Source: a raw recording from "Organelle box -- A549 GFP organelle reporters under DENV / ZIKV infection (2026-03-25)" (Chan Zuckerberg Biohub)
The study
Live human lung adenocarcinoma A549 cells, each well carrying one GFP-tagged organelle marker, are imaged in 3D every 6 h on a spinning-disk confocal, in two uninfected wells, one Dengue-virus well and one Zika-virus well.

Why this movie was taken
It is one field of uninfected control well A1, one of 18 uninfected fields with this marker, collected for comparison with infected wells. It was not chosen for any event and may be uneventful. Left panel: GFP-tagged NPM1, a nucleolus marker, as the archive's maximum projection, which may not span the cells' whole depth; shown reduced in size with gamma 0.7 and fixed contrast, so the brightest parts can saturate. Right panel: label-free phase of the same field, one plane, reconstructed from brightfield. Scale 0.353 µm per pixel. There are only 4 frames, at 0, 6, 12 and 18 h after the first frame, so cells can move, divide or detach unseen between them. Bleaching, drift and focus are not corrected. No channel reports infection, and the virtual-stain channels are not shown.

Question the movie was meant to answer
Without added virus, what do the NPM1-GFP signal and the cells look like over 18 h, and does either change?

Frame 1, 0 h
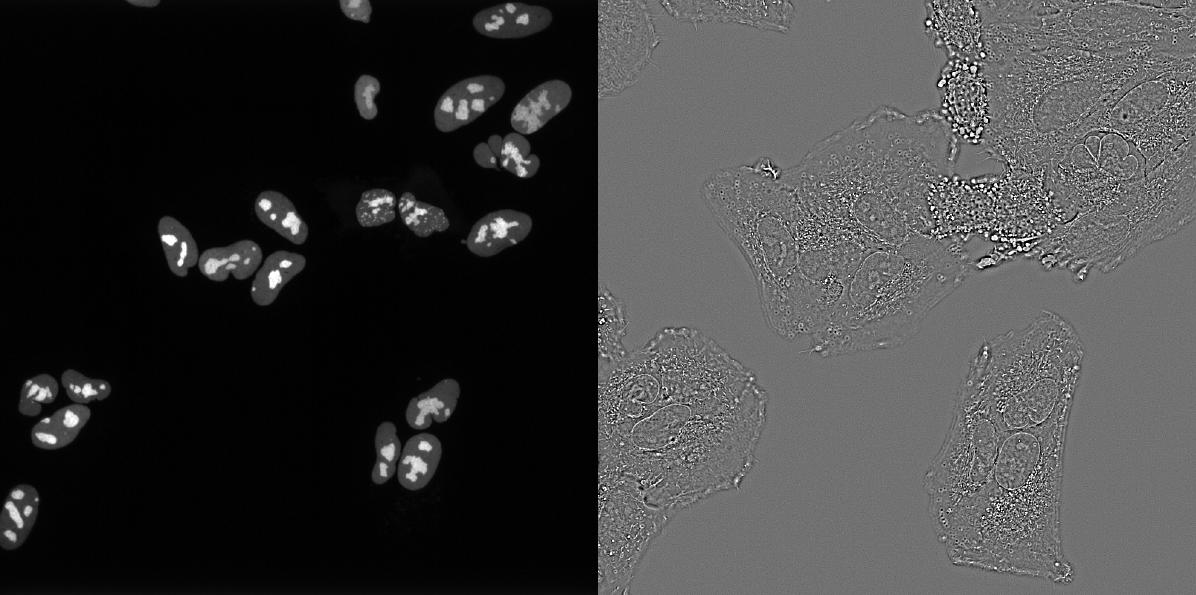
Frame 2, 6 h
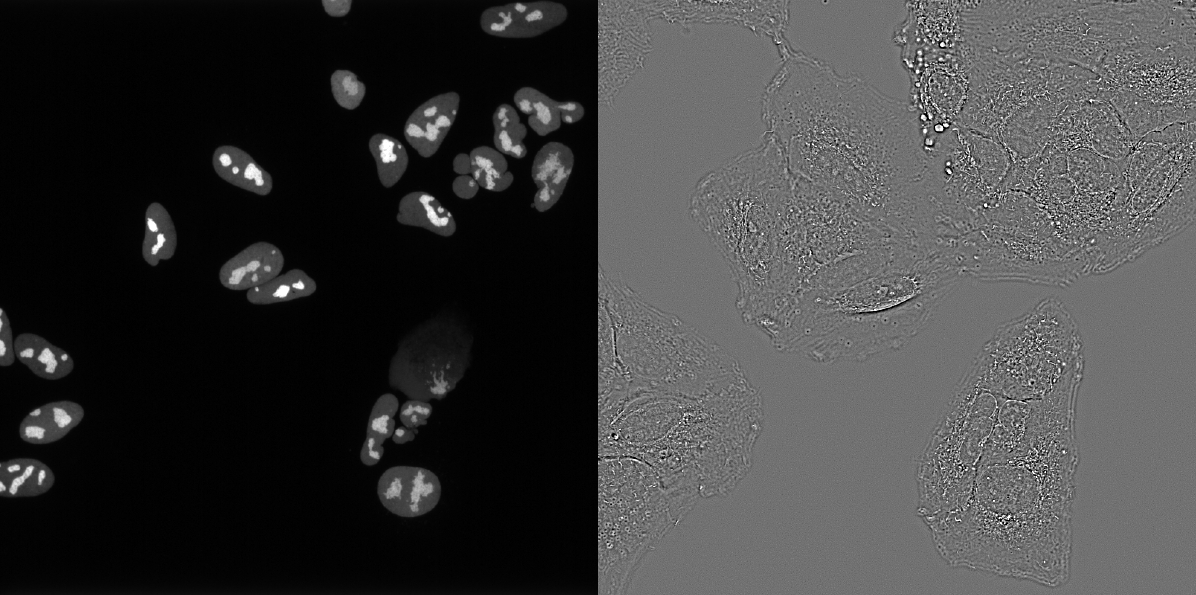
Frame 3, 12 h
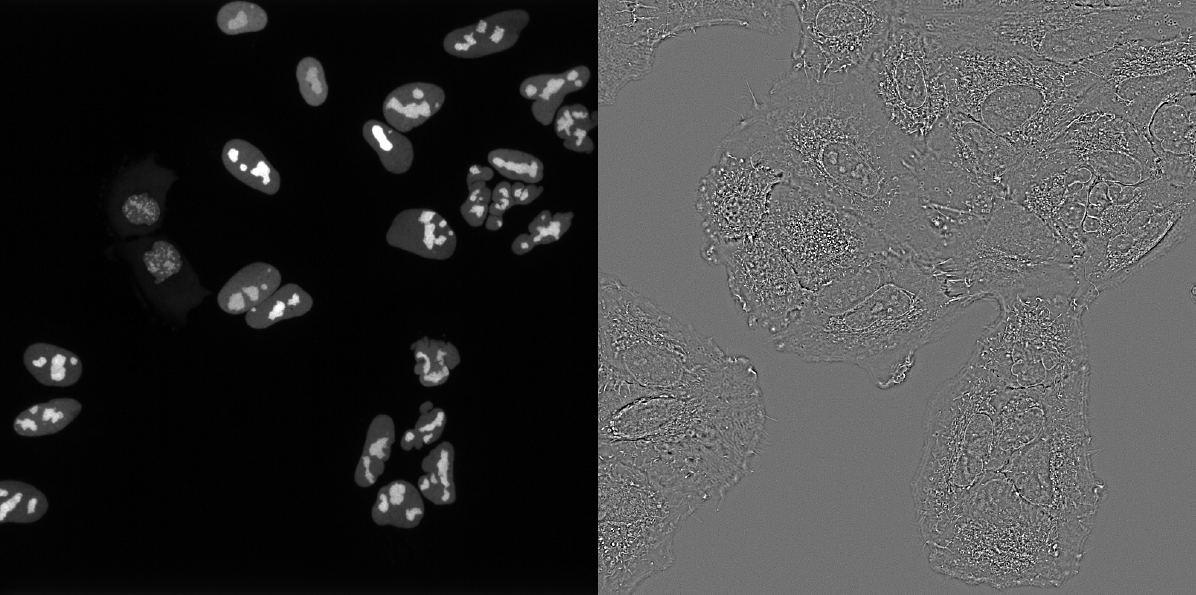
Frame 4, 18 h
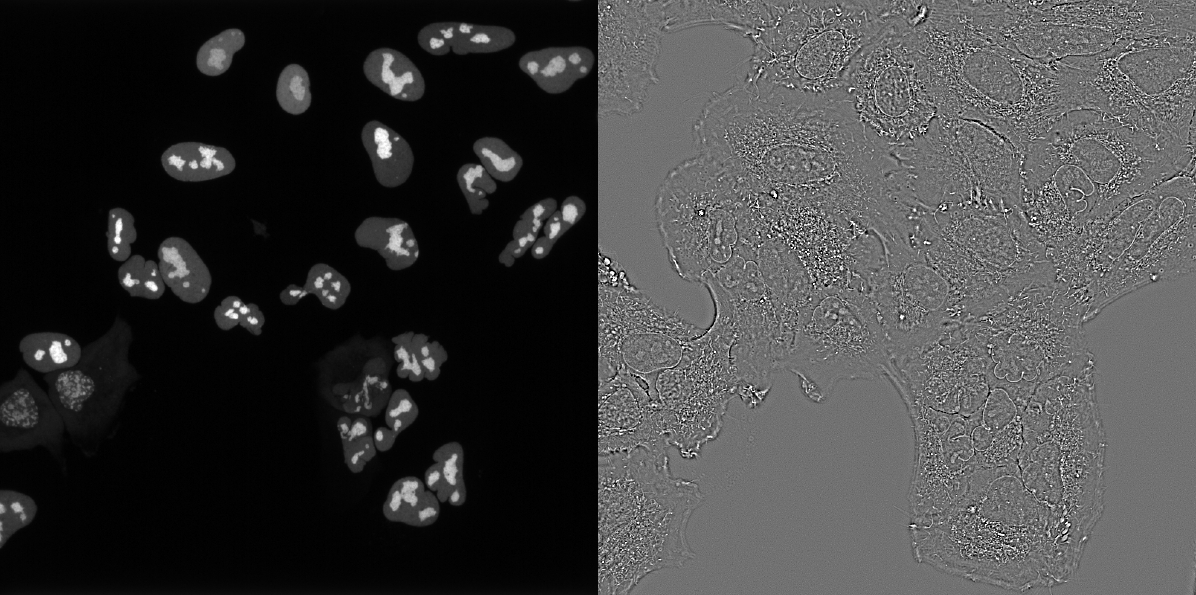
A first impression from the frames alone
NPM1 spreads through the whole body of one of two probable sisters, around a branched remnant, in two lineages of one island. Seen: at 6 h one spread cell has NPM1 throughout its body, a branched bright cluster and no bounded nucleus, beside a small fragmented nucleus that keeps its NPM1. At 18 h a second founder's place holds a similar dispersed cell beside a ragged, NPM1-retaining nucleus. Known: mitotic cells release NPM1, but daughters normally re-import it in step, as the left-island pair appears to do at 18 h, and NPM1 can remain on chromosomes as perichromosomal material. Inference: nuclear compartmentalisation failed or was delayed in one daughter, or its envelope ruptured soon after. Repetition among neighbours suggests a shared clonal defect or local stress. An abnormal spread prometaphase or mitotic slippage without division is still possible, because the sister relationship is inferred across 6 h gaps.

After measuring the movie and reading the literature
Leaky nucleus in one of two probable sisters
In one island of uninfected lung cancer cells, two cells spilled a nucleolar protein through their whole body while a probable sister kept most of it in the nucleus, and in one of them a contained, ragged nucleus stood in its place six hours later.

The deciding tests, DNA, envelope or NLS reporters filmed through mitosis, cannot be run here, and a test of whether the bright remnants are coarser than ordinary early-G1 nucleoli came out negative. What follows is therefore a cautious reading of two cells in one island.

NPM1 normally sits in the nucleus, so NPM1 throughout a cell means mitosis or an open nuclear barrier. Both reported cells are real. The island held three nuclei at 0 h and four, five and six bodies afterwards. At 6 h the top founder (381k GFP units) was replaced by a dispersed cell and a fragmented nucleus (241k and 275k). At 18 h the left founder (327k) was replaced by 240k and 257k. An ordinary division here shows a similar rise. They are probably sisters, but the divisions were unseen and projected totals are rough: the 6 h cell's own total rises to 361k once contained.

Clear metaphases in this line, even spread ones, are uniform, brighter in the body and lack bright remnants; the two dispersed cells keep about 30 and 42% of their GFP in remnants. At 18 h dim bounded lobes are visible, contrary to the first reader's picture of no nucleus. At 12 h, unnoted by that reader, one ragged contained nucleus stands where the 6 h cell was. A mitotic cell should have left two.

Could this be a simple lag between sisters? Four of five ordinary pairs had cytoplasmic levels within 1.7-fold, but one differed 2.7-fold. The 6 h pair differs about nine-fold with its sister at background. The 18 h pair differs about four-fold and its sister has a faint haze, so a lag stays open there.

In 1 of 5 other movies, a Zika-well field, a lobed-nucleus cell leaks, is contained, and a similar cell at that place leaks again. None of three other uninfected fields shows a match, and no other movie shows the one-sister form. A clonal defect or local stress cannot be judged.

I favour temporary loss of containment in a recent daughter (about 75%), with rupture of a formed nucleus somewhat ahead of delayed assembly. Abnormal mitosis keeps about 15%.

The record reports none of this. The nearest paper opened, PMC4962089, describes spontaneous reversible rupture, rarely even in wild-type human cells; blebs also arise mainly within 12 h of mitosis. Left as new is only NPM1 as witness and the one-sister pattern, in two inferred pairs. It is a modest case of a known kind.

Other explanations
1. Delayed envelope assembly, or a plain lag between sisters (about 30%). For: recent division; 18 h haze; 1 of 5 ordinary pairs differs 2.7-fold; shape test cannot exclude early-G1 nucleoli. Against: 6 h sister is already at background cytoplasm; visible lobes are far dimmer relative to nucleoli than in ordinary pairs by eye; ZIKV_4.
2. Spread or abnormal mitosis, or slippage (about 15%). For: spread mitoses are real here (uninfected2_1 at 18 h, uninfected1_6 at 12 h), some mitotic-looking ZIKV_8 cells keep GFP specks (maximum grey 81 in one), and no outline is visible at 6 h. Against: clear metaphases are uniform, local median 40-61, maximum grey 37-41 where isolated, against about 23 and 135-147 here; one nucleus at 12 h; four bodies at 6 h. Slippage in one daughter straight after a division is implausible but not excluded.
3. One multinucleate cell: under 5%; dark phase boundary and background cytoplasm round the 6 h fragment.
4. Dying cell: under 5% for the 6 h cell; unseen fate for the 18 h cell.
5. Clonal defect, local stress or chromatin bridge as the cause: not testable with 2 events and no DNA channel.
6. Projection, focus or display: a maximum projection could overlay a cell above another and mislead totals, but cannot easily create GFP filling one phase-bounded body; neighbours in the same frame are normal.

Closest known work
Nearest: PMC4962089 (opened in passages): spontaneous, non-lethal, transient rupture in lamin A/C-deficient MEFs and in human HT cells, including 5-10% of wild-type HT cells; recovery half-time 54 +/- 44 min (MEF-LKO), about 23 min (HT-WT). Same: reversible leak, misshapen nuclei. Differs: NLS and H2B reporters, dense sampling; the passages read do not treat sisters or NPM1. Left as new: NPM1 as witness in A549, and leak in one probable sister (2 of 2 events, one island).
PMC13761373 (opened in passages): MEF nuclear blebs typically form within 12 h of mitosis and precede multiple ruptures. Differs: mouse, blebs.
PMC8750110 (review, opened in passages): rupture in cells with chromatin bridges; a lead only.
PMC10329659 (opened in passages): A549 among lines squeezed through 3 µm pores; imposed confinement.
PMC11123513 (review, opened in passages): mitotic reassembly and rupture repair.
PMC4032110 (abstract only): perichromosomal NPM1 and Ki-67, background to the mitotic rival.
PMC12528419 (opened, no match for rupture or leak).

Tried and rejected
Focus-number and focus-size test for coarse versus speckled remnants: failed to discriminate, so not used as evidence. Claim that ordinary sisters import in step: narrowed to 4 of 5 pairs after the 2.7-fold pair was measured. Automatic census of diffuse cells: 57 candidates, many ordinary nuclei, so classification was visual and no rate is claimed. The mean of the 6 h ring was contaminated by the dispersed neighbour, so medians were used. Display or focus artefact rejected. DENV fields not opened. An eleventh search was refused.

